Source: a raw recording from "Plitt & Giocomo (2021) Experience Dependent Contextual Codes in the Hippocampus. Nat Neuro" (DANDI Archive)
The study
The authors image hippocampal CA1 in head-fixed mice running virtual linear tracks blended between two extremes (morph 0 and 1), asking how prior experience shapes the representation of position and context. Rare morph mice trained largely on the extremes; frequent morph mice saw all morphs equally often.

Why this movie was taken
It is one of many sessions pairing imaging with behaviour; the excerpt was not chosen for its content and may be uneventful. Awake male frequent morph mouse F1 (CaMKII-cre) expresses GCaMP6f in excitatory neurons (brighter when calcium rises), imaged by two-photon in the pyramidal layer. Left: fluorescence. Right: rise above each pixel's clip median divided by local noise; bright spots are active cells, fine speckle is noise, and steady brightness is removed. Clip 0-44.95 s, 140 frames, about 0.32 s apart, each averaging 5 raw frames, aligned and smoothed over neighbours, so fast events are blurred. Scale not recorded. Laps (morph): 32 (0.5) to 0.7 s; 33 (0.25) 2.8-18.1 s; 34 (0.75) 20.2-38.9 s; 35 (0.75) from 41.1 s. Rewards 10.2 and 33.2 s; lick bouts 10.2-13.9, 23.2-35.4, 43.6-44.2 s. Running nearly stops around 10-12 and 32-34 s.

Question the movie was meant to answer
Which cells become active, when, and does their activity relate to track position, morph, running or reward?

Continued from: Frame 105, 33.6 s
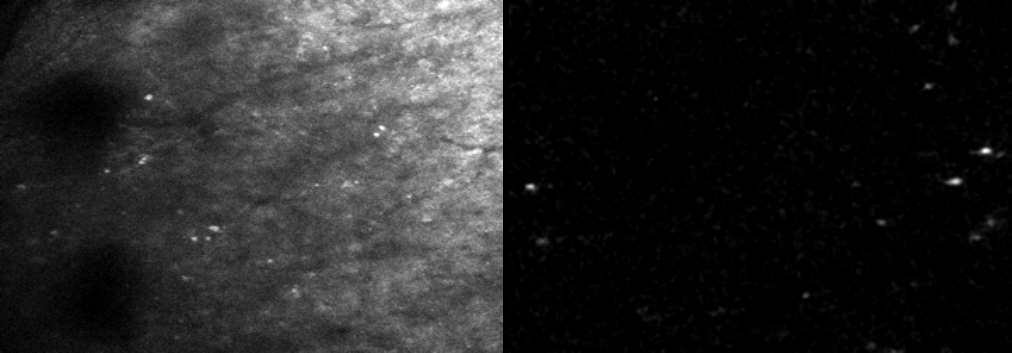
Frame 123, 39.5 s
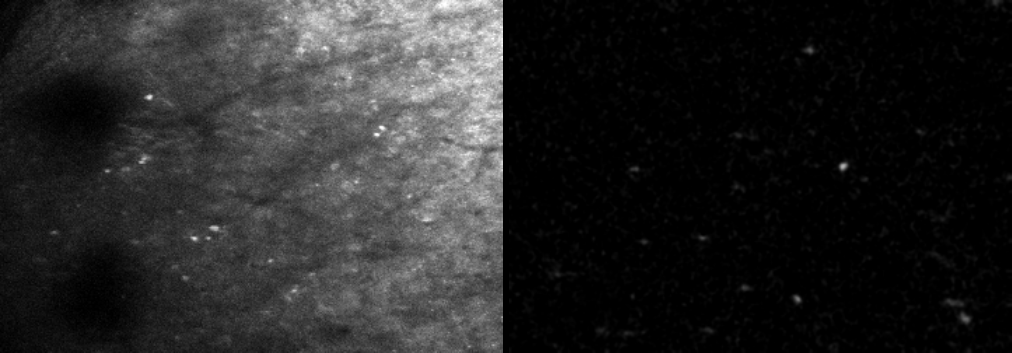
CA1 lets its stopping-place group fall away by 35.6 s and recruits another as the mouse finishes lap 34; lap 33's strongest stopping-time cells stay silent after this reward. That weakens a fixed reward or stopping response in them, though the reward came at 338 rather than 303 cm and morph also differed.

One neuron does return: the cell with a process that flares at 34.6 s, 1.4 s after reward, also rose while the mouse stood on lap 33, peaking 2.4 s after reward. Its positions differ by over 30 cm, so it is a candidate for reward- or pause-related firing; other work finds CA1 cells whose fields follow a moved reward [PMC12229899]. Its process fades faster than its soma even after scaling each to its peak.

After licking ends at 35.4 s, a cell between the shadows' levels is strongest at 37.5 s, joined by one with a short process beside the lower shadow; both fade by 39.5 s. The first is the tailed cell from the end of lap 32, so it probably prefers the last part of the track, though it was silent at lap 33's end. Two of lap 33's end cells also return near 37.5 s, one weakly.

Around the lap's end activity is otherwise sparse. A star-shaped site far from the vessels, a bright centre with fine radiating branches, flares at 38.5-39.5 s, perhaps a neuron with dendrites lying in the plane. A distant compact cell, faint at 38.5 s, is bright again at 39.5 s.

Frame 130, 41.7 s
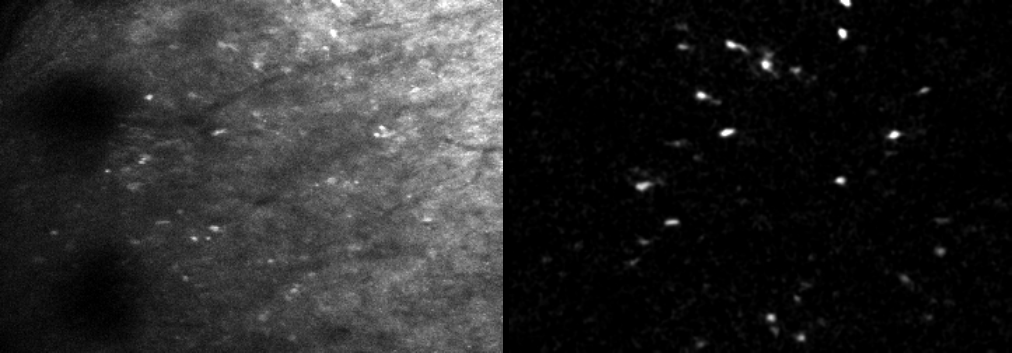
CA1 climbs from a lull to a large active group across the gap between laps and the start of lap 35 (morph 0.75), the third lap start here to be preceded by recruitment. The distant compact cell has almost faded by 40.1 s, so its burst was brief. A cell to the side of the upper shadow and an adjoining pair flare by 40.1 s. The pair then weakens, while the cell holds to 40.7 s. A short, elongated cell nearer the lower shadow takes over by 40.7 s and lasts across the lap boundary. These cells rise before the lap begins at 41.1 s, so its morph cannot drive them.

A second wave strengthens after the start: a central cell is strong by 41.4 s, and several cells, two with short processes, go from faint to strong by 41.7 s. There is no reward or licking to explain them.

At least six of these sites, including the elongated cell, the central cell and part of the pair, also fired around the starts of laps 33 and 34, each within about a second of the same phase. CA1 therefore repeats a lap-start sequence across morphs 0.25 and 0.75. Since the gap always lasts about 2.1 s and running speed is similar, time since the last lap and position on the new one still compete.

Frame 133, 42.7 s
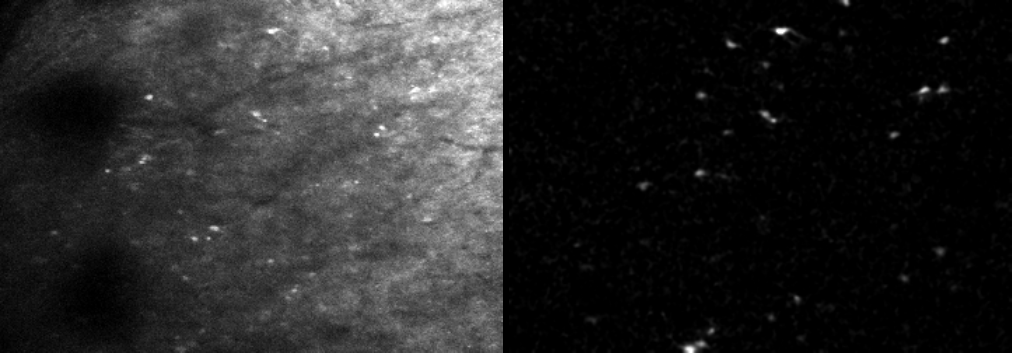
CA1 swaps most of its early-track group for a smaller new one as the mouse runs on through lap 35. The short, elongated cell near the lower shadow is faint by 42.0-42.4 s, and most others fade by 42.7 s, consistent with GCaMP6f decay after short bursts. The cell between the vessel shadows peaks near 42.0 s. It is the same cell that led this stretch of lap 34, whereas on lap 33 it fired near 200 cm; a field that differs with morph would fit, but so would a change from one lap to the next.

New cells join in turn. One far from the vessels peaks at 42.0-42.4 s, as it did early on laps 33 and 34. A cell beyond the lower shadow and the cell with forked processes strengthen to 42.7 s, suggesting continued firing. The forked cell is the one with the curved process on lap 33, where it also joined after the first wave. All rise before licking resumes at 43.6 s.

Both morph 0.75 laps lose their early group by about 70 cm, sooner than lap 33. The mouse runs no faster on these laps (34-38 against 43 cm/s), so speed does not explain the difference; morph or lap-to-lap variability could.

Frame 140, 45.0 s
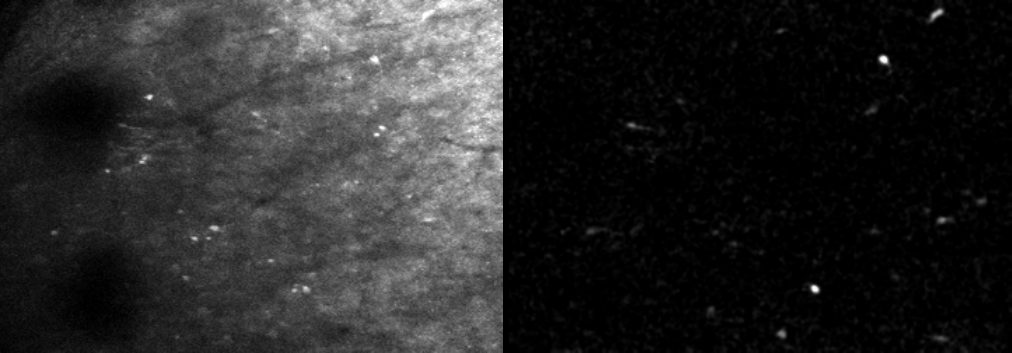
CA1 lets its early-track group fall silent, then recruits a smaller set as the mouse runs on through lap 35, at roughly 100-140 cm, and licks briefly. The cell with forked processes and the one beyond the lower shadow outlast most others, but both have dimmed by 43.3 s, when few cells are active.

A compact cell far from the vessels is absent at 43.3 s and intense by 44.0 s, straddling lick onset at 43.6 s, so licking or position could drive it. It had not fired on the earlier laps. A second, barely detectable at 44.0 s, becomes intense with its curved process, probably a dendrite, by 44.6 s. It stays strong after licking ends at 44.2 s, so licking alone probably does not sustain it, though smoothing and GCaMP6f decay blur this. Fine processes near the upper shadow also brighten.

The second cell is lap 34's hooked cell. It, the fine processes and an elongated distant site were all active on this part of lap 34 and silent on lap 33, so they are candidates for morph-dependent cells. The match is loose: the hooked cell began near 150 cm on lap 34 and near 120 cm here, and licking preceded it both times. Two same-morph laps against one other cannot establish morph coding.

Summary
CA1 pyramidal neurons fire sparsely. Excitatory input drives a few cells, inhibition probably silences most, and GCaMP6f reports each burst as a calcium rise that outlasts the spikes. Small, scattered groups took over from one another through nearly the whole clip. A lap-start sequence recurred: many of the same cells rose around the starts of laps 33, 34 and 35 (2.6-5.5, 19-22 and 40-43 s), some before the lap began. Part of lap 33's early group fired again at 9.1-9.7 s, just before the mouse stopped for reward at 10.2 s. Three cells beyond the lower vessel shadow then appeared together. Some cells stayed active during the stop and declined from about 11 s; three others dimmed while the mouse stood and fired again as it ran off (13.6-15.5 s). On lap 34 activity narrowed to one sustained cell near 29.8 s. One of lap 33's trio returned at 31.4-32.7 s, before reward at 33.2 s, but the strongest stopping-time cells did not. Lap 35 ended in a lull, then a few strong cells (44.0-45.0 s).

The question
Partly. The movie shows clearly which sites activate and when, and the field is steady enough to match sites across laps. Eleven sites fired around all three lap starts, and population activity aligned to lap starts correlated at 0.31-0.43, against at most 0.06 for other alignments. Two sessions from another frequent-morph mouse show no such repeat, so starting a lap does not produce it automatically. The repeat spans morphs 0.25 and 0.75 and occurs without reward or licking, so position near the start, or time since the previous lap, drives it. Beyond about 100 cm laps 33 and 34 shared few sites (7 of 44 on each, where chance predicts about 15), which fits a change with morph but rests on one lap of each. The trio cell active near 300-360 cm on lap 33 and 305-325 cm on lap 34 favours position over reward or stopping. The silence of lap 33's strongest stopping-time cells at the second reward argues against a fixed reward response in them, though reward position and morph also differed. One cell peaked 2.4 and 1.4 s after the two rewards, over 30 cm apart, and is a candidate for reward- or pause-related firing. Cells fading during licking (24.9-25.5 s) argue against licking alone. Many laps are needed to settle morph.

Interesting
1. Cells switch on between laps, before the next track begins (2.6, 18.8-20.0, 40.1-40.7 s), and some are the same cells each time. They may encode the transition or elapsed time; running speed hardly changes. I am confident of the timing and recurrence but not the cause; varying the gap's length, here always about 2.1 s, would test it.

2. Two kinds of cell share the stop on lap 33. Some fire through it (11.0-12.6 s), while others fire on arrival, dim, and fire again on leaving (10.7 and 13.9 s). The second kind may be place cells suppressed by immobility, the first driven by time since reward or internal state. Confidence is moderate, from one stop; enforced stops at varied places, with electrical recording, would separate these.

3. The hooked cell, an elongated distant site and fine processes beside the upper shadow fire on both morph 0.75 laps (from about 23-25 s, and at 44-45 s) but not on lap 33. They could be morph-dependent place cells, but their onsets do not match exactly in position. Confidence is low; repeated laps of each morph would test it.

